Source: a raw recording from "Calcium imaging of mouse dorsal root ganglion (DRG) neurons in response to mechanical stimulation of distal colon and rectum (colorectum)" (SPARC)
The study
Mouse colorectum, spinal nerves and attached dorsal root ganglia (T12 to S1) were kept in 32–34°C Krebs solution. The colorectum was distended, sheared by fluid flow or perfused with chemicals while whole ganglia were imaged, to test which sensory neurons respond and in which ganglia they lie.

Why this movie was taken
It is one of many recordings, not chosen for what it shows, and may be uneventful. It films the live L5 ganglion of mouse 20200907 (saline group; sex and age not given) by widefield. VGLUT2 sensory neurons express GCaMP6f, brighter when calcium rises. The stimulus, read from the file name, is graded distension (15 to 60 mmHg); onset times are not recorded. Only a small share of a ganglion's neurons serve the colon. Left: fluorescence, reduced in size. Right: the same field, aligned, showing each spot's rise over baseline relative to its surroundings (black none, white 6%), lightly smoothed. It hides field-wide changes; focus shifts, movement or debris can light it up, and rings or crescents when tissue shifts are probably dust. 175 frames, one in 7 of 1225, so brief events can be missed; no time stamps or known scale.

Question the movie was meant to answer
Do any neurons in this ganglion change calcium during colorectal distension, and if so where and when?

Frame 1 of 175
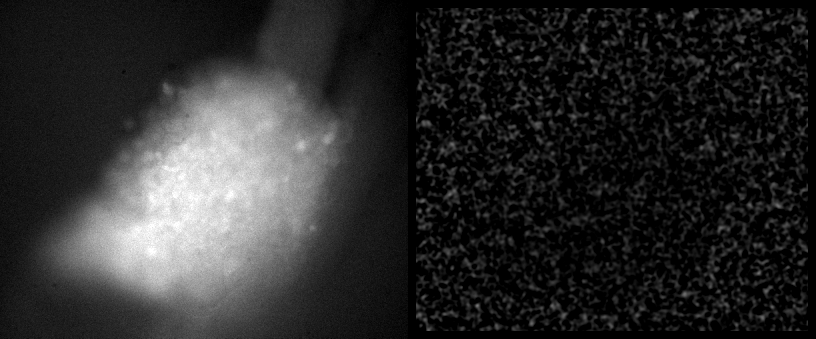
This L5 dorsal root ganglion is a packed cluster of sensory cell bodies, each with a single axon that splits, one branch running to peripheral tissue and the other to the spinal cord. The many small bright spots are probably VGLUT2 neurons filled with GCaMP6f. The ganglion tapers into a bright stalk at one end and meets a dimmer band at the other, probably its nerve and root, though which is which cannot be told here.

In a colonic afferent, distension stretches endings in the gut wall, opens mechanically gated channels and triggers spikes. Spikes that reach the cell body open voltage-gated calcium channels, so GCaMP6f brightens; stronger pressure should raise firing or recruit higher-threshold neurons. In mice, colorectal afferents lie mostly in thoracolumbar and L6–S1 ganglia. In an earlier optical study of the L5–S1 ganglia, only 7 of 791 responders lay in L5, all of them high-threshold (PMC6513768). Most neurons here, serving leg and skin, should therefore not follow colonic stretch.

No neuron can yet be called active: the change map is fine speckle, fainter over the bright ganglion than over the dim surroundings, as expected of camera noise, and its faint clumps cannot be told from noise in one frame. The brighter cells near the ganglion edge are therefore not evidence of firing; they may express more sensor, hold higher resting calcium or lie in better focus.

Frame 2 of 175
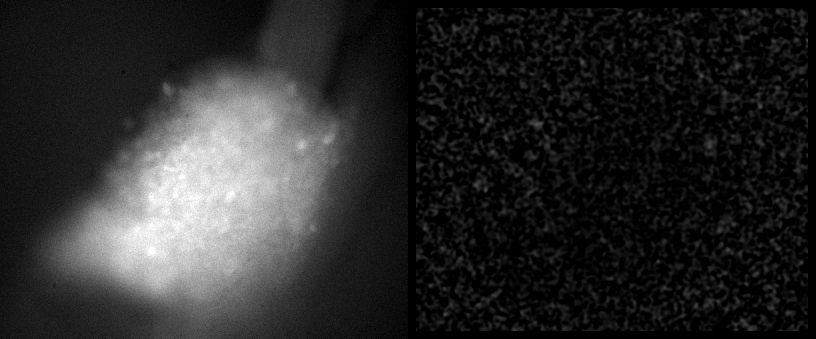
Most of the ganglion's neurons still appear to be at rest, and the speckle in the change map has mostly been redrawn and dimmed, as expected of noise rather than of cells switching on or off.

Two cell-sized patches now stand clear of the speckle. One overlies the dim spot just off the ganglion's edge, probably a defocused cell body. The other overlies one of the bright cells near the opposite edge. Weak patches lay over both in the first frame, so no onset is seen: both cells simply start the recording slightly brighter than their later baseline. Resting calcium settling down is possible, but early bleaching of a bright cell or a slight shift or refocusing of these high-contrast spots would look the same, so neither counts as a response.

Either the colon is not yet being stretched, or any stretch is not driving clear firing in these cells; without onset times the two cannot be separated.

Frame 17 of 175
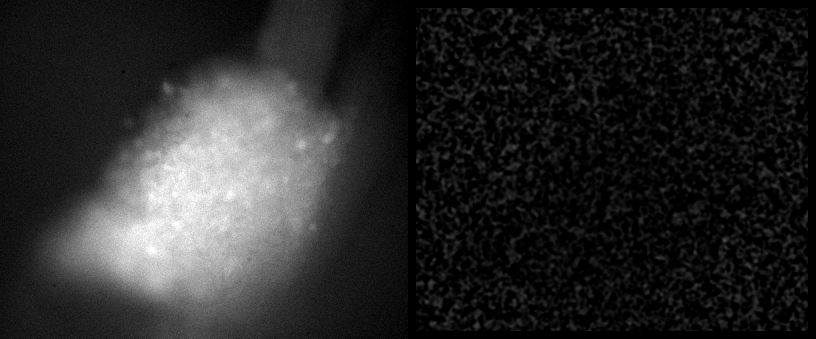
One neuron in the ganglion probably lets in a brief pulse of calcium. A soma-sized patch, about two cell diameters inward from the bright edge cell, lights up at frames 15–16 and is nearly gone by frame 17. Its fluorescence rises about 3.5% above its surroundings, then falls within a few sampled frames. GCaMP6f in these somata is known to rise more than 3% for a single action potential and to recover within 1–2 seconds (PMC6513768), so one or a few spikes would suffice. A single small event could still be chance, and its onset cannot be tied to a pressure step.

The two earlier patches behave differently. The one over the dim spot sinks into the speckle by about frame 10. The one over the bright edge cell weakens unevenly and dips only at frames 17–18. Such slow change suggests bleaching, settling of focus or slowly falling calcium rather than discrete firing.

The other neurons give no sign of sustained firing. If distension has begun, it has not driven the visible population as a whole.

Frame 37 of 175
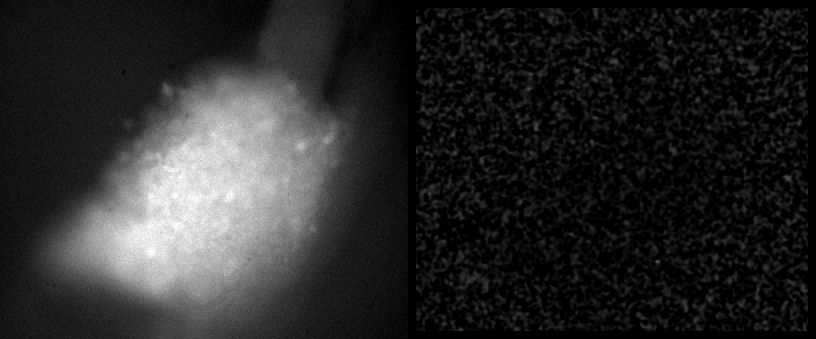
The same neuron brightens again, at frames 31–33, which makes a real calcium transient much more likely than chance. The patch fills the same soma-sized area, rises about 3% in one sampled frame and fades over the next two, the fast rise and slower fall expected when a short burst of spikes opens calcium channels and the cell then buffers and pumps the calcium away. Sixteen sampled frames separate the two events, so the cell is firing sparsely, not steadily. Either a weak stretch input or spontaneous spiking could do this.

The edge cell's patch returns after its dip and keeps fading unevenly. The dim spot off the opposite edge also brightens again, near frames 33–38. At the same time a pinpoint much smaller than a soma appears in the lower ganglion, over a tiny dark speck. This coincides with a small tissue shift, so dust seen against moving tissue explains the pinpoint, and the shift may explain the dim spot too.

The rest of the ganglion shows no sustained firing. Whether the colon is yet stretched remains unknown.

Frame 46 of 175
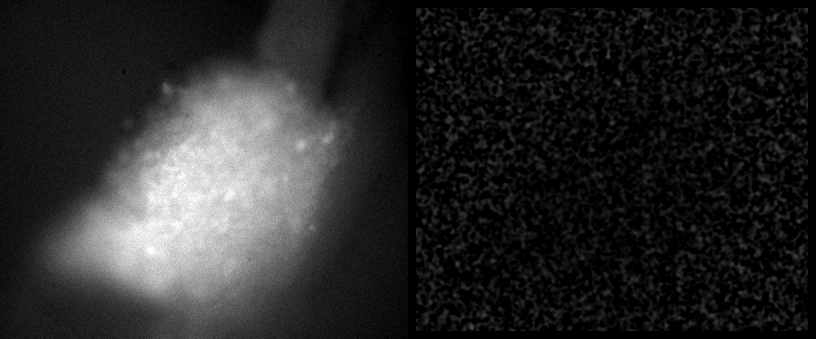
The intermittently active neuron gives a third, weaker calcium transient at frames 43–45, back at baseline by the current frame. It occupies the same soma-sized area as before and adds only about 2%, as expected if fewer spikes occurred or if the peak fell between sampled frames. The events come 16 and then about 13 sampled frames apart, so this could be slow, roughly regular spiking of a cell with its own ongoing drive, but three events are too few to establish a rhythm or to link it to pressure.

The pinpoint in the lower ganglion strengthens until about frame 40 and then sinks as the tissue returns to its earlier position. It never spreads over a soma, and it stays on its dark speck, so it is dust rather than a second responder.

No neighbouring neuron follows the active cell. Firing confined to one soma fits either a rare colonic afferent in L5 or a cell serving another tissue.

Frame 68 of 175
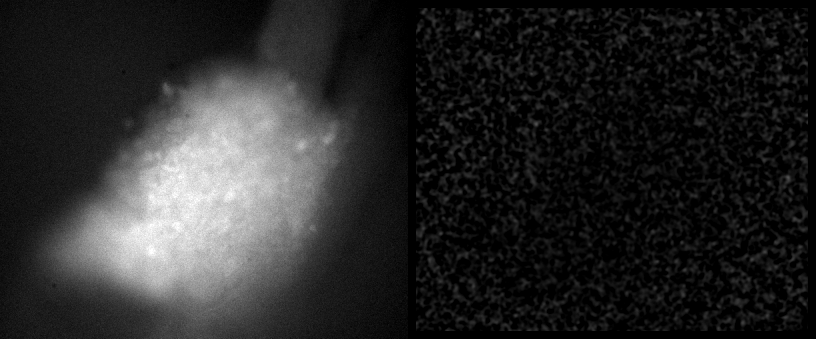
The intermittently active neuron falls silent through this stretch: it gives no fourth transient, and its calcium stays at the level held between its earlier pulses. The gap is already longer than the earlier ones, so any impression of a regular rhythm weakens.

The bright edge cell flickers weakly at two moments, near frames 47 and 59, and the dim spot off the opposite edge brightens near frame 68. Both are places where a small shift or focus change shows easily, and neither gives a distinct, repeatable transient like the active neuron's, so they remain ambiguous.

Almost two-fifths of the recording has now passed. A colonic afferent firing steadily through a held pressure step would probably keep its soma calcium raised across many sampled frames, because GCaMP6f signals from successive spikes add up. No cell in focus does this. That argues against sustained, strong firing but not against a few spikes at each stretch, or a responder too deep to resolve. Whether the colon is still unstretched or already distended remains unknown.

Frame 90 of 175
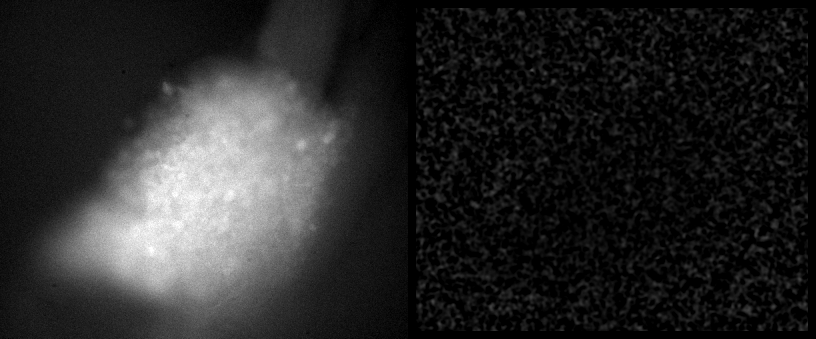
The neuron that fired sparsely earlier gives another small calcium transient, at frames 77–79, after a silence of about 33 sampled frames. It again fills the same soma-sized area, but adds only about 1.3%, the weakest pulse so far; a single spike caught off its peak would be enough. Its irregular timing is hard to match to a series of equal pressure steps, though without onset times this is not a test.

The edge cell's patch also returns briefly near frame 75, without spreading to its neighbours. The faintest clumps elsewhere, including a loose one near the ganglion's flank, are no stronger than the surrounding flicker and do not count as firing.

As the recording passes its midpoint, most neurons in focus still show no sustained firing. If pressure steps have already been delivered, they have not recruited a visible group of cells, which fits sparse colonic innervation from L5. The strongest stretch may still be to come.

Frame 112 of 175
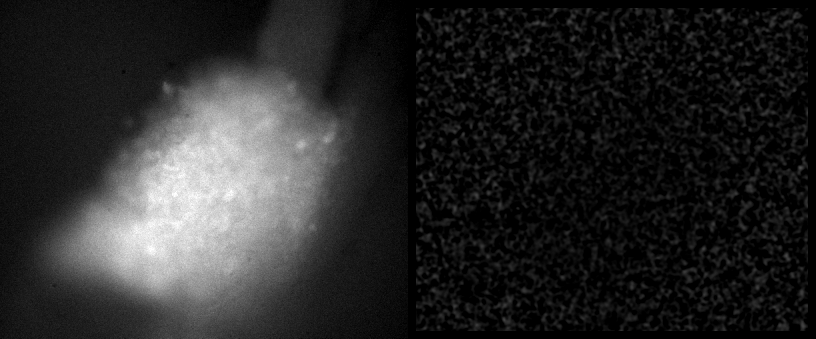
The intermittently active neuron is quiet again, with its calcium at the between-pulse level throughout this stretch. The bright edge cell flickers once, near frames 95–96, then settles closer to its surroundings. It has been fading relative to them since the start, about 1% in all so far, a drift too slow and uneven for one burst of spikes; bleaching or focus is more likely.

Nearly two-thirds of the recording has now passed. The one active cell has fired only in brief pulses separated by long silences, and no other cell in focus has produced a clear transient. If pressure steps have been delivered, they have not produced a lasting somatic calcium rise in any resolved cell. The simplest guess is still that most of these cells supply leg, skin or other tissue, where endings would not be stretched. Silence cannot show that a colonic afferent is insensitive to stretch, because no cell in view has been identified as one.

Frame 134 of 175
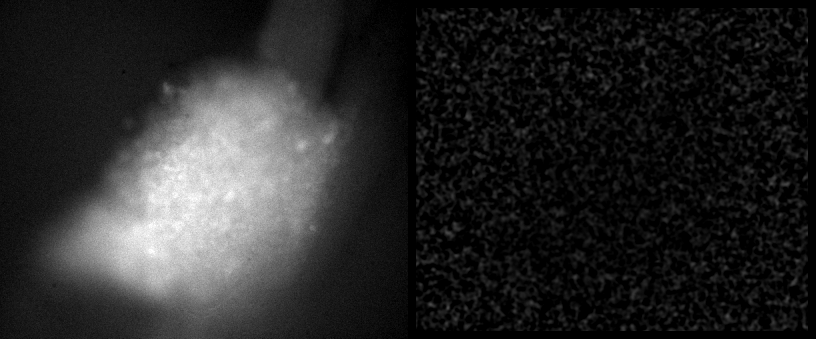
The intermittently active neuron now fires two calcium transients close together, at frames 113–116 and 120–122. The two adjoining peaks are among its clearest, about 3.7% and 2.9%, in the same soma-sized area, with a fast rise and a fall over two to three sampled frames. The tissue barely moves at these moments, so movement does not explain them. The shorter gap, about six frames instead of 13 to 36, means that firing rose briefly. Colonic stretch, input from another tissue or chance clustering of spontaneous spikes could each do this. Calcium then returns to baseline and stays there to the current frame.

A second patch, deeper in the ganglion, appears once at about frames 119–121. It is fainter and does not recur, so it is only a possible second cell. The pinpoint in the lower ganglion flickers again over its dark speck and is dust. A faint clump at the dim tip of the bright stalk is barely above the noise; the stalk is probably mostly axons, so this is not a somatic response.

About three-quarters of the recording has passed with brief pulses in one neuron but no sustained response in any cell in focus.

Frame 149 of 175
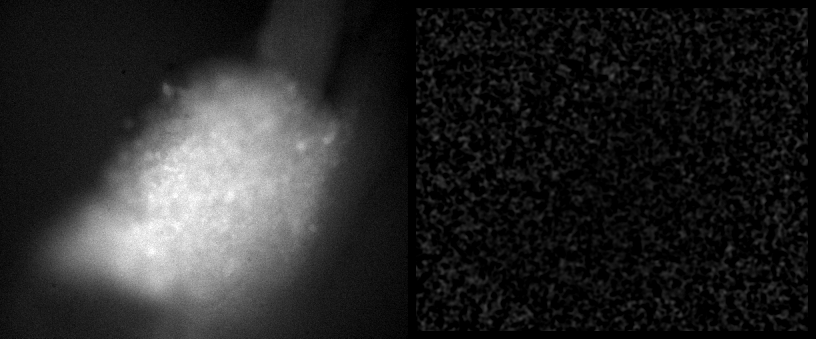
The intermittently active neuron is silent through this stretch, with its calcium at baseline since its pair of transients. No other cell body gains calcium clearly. The faint clump at the tip of the stalk fades within a sampled moment or so, so it was probably noise rather than calcium entering axons, and other bright grains of the change map come and go outside the ganglion, where there are no clear cell bodies to fire.

About 85% of the recording has now passed. If pressure is rising step by step, a stretch-driven afferent should fire at least as much at the later, higher steps as at the earlier ones. The active neuron instead stops, which weakens the case that it is following colonic pressure, unless the distension has already ended or its ending has adapted. Sparse colonic supply remains the simplest guess for the quiet majority, but unknown step times, brief firing and deep cells still prevent a firm negative.

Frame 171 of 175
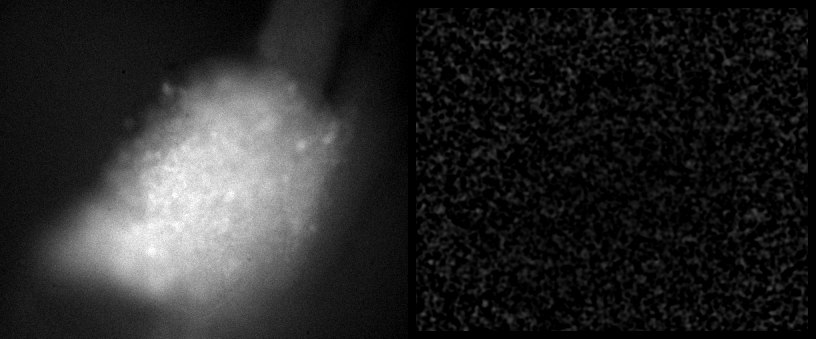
The ganglion's neurons stay quiet almost to the end of the recording. The intermittently active cell gives no further transient, and no other cell body gains calcium clearly. One faint, loose clump in the dim area just off the ganglion's flank, present in the current frame and faintly in the one before, has no visible cell body beneath it and is barely above the flicker, so it does not count as firing.

The active neuron has now been silent for about 50 sampled frames, longer than any earlier gap. If the 60 mmHg step falls in this last part, the cell did not answer it detectably; if distension ended earlier, the silence could be its return to rest. The recording therefore shows that one neuron fired sparsely but not what drove it. It does not show that the quiet neurons lack colonic endings: a few spikes, a burst between sampled frames or a deep responder would escape it.

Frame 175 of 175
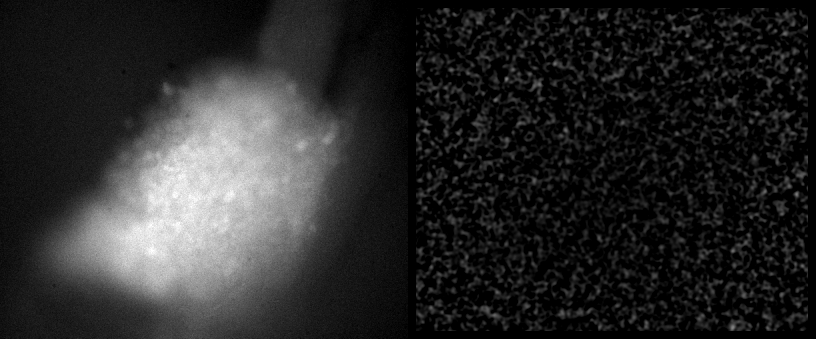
The ganglion's neurons finish the recording quiet, with the intermittently active cell still at its between-pulse level. The clump off the flank is gone by the next sampled moment, so it was noise.

In the very last frame the speckle strengthens across the whole field, including tissue-free areas, so this is not a burst of firing. It probably reflects less smoothing at the end of the series, and the same would explain why the speckle dimmed after the first frame. A tiny ring appears then near the ganglion's edge, smaller than a soma and hollow, as noise or dust would be, whereas calcium should fill a cell.

The answer is therefore that one neuron produced six brief calcium transients, all in the first 70% of the recording, while no neuron in focus showed a sustained distension response. The active cell could be a rare colonic afferent, but its scattered pulses and its silence at the end fit sparse ongoing firing at least as well. Unknown stimulus times leave its drive, and the colonic role of L5, open.

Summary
L5 sensory neurons carry signals from peripheral tissue to the spinal cord. In colonic afferents, stretch is known to open mechanically gated channels and trigger spikes; spikes reaching the cell body admit calcium, which brightens GCaMP6f. Few L5 neurons should be driven this way: an earlier optical study of L5–S1 found only 7 of 791 colorectal responders in L5, all high-threshold (PMC6513768).

One neuron, near the bright edge cell, gave six brief calcium transients, at frames 15–16, 31–33, 43–45, 77–79, 113–116 and 120–122. Each filled the same soma-sized area, peaked about 1.3–3.7% above its surroundings and faded within two to four sampled frames. A single spike is known to add more than 3% in these somata (PMC6513768), so each pulse may be one or a few spikes. The cell was silent from frame 123 to the end. A fainter patch elsewhere, at frames 119–121, appeared once and is only a possible second cell.

One bright edge cell started slightly bright and faded unevenly, by about 2% relative to its surroundings over the recording; bleaching or focus is likelier than firing. The pinpoint in the lower ganglion, strongest at frames 33–40, lies on a dark dust speck and follows tissue movement. The strengthened speckle at frame 175 is probably a processing effect. The remaining neurons showed no clear calcium change. Times in seconds and pressure steps are unknown.

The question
Yes, at least one neuron changed calcium during the recording, at the frames listed above; frames 114 and 121 show it best. Whether distension caused it cannot be told. The pulses are irregular, spread over the first 70% of the recording and absent from the last 30%, where the highest pressures might be expected, so sparse ongoing firing fits at least as well as a stretch response.

Another recording of this ganglion under the same stimulus, probably at a different focal plane (Lyr3), shows a patch at the same position firing sparsely at first, then in stronger repeated bouts from about frame 105 to the end. This supports a real, active neuron and shows that the sensor can report its firing. The late build-up there could be a response to rising pressure, but the late silence here does not match it.

No resolved cell fired strongly and continuously. The movie cannot exclude a few spikes, bursts between sampled frames or deep responders among the quiet cells, and it does not show that L5 lacks other colonic afferents.

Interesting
1. A single neuron fires repeatedly while its neighbours stay quiet. It could be a high-threshold colonic afferent, an afferent from another tissue or a spontaneously active cell. I am fairly sure of the transients, but unsure of their cause. Repeated distension with logged pressure, an unstimulated recording and colonic retrograde tracer would separate these; full-rate recording would show how many spikes make each pulse.

2. The active cell's position is not marked by a bright cell at rest. The brightest edge neurons are not the ones that fire, so resting brightness here is a poor guide to activity. The active soma may lie partly out of focus, which would dilute its transients; the larger ones in the other recording fit this. Focal stacks during stimulation could decide.

3. The tapered stalk is much brighter than the dim band at the other end. If these are nerve and root, they may differ in their content of labelled axons or deep cell bodies, but depth and scattered light could also explain it. This is a guess; optical sectioning and axon tracing with VGLUT2 reporter staining would test it.

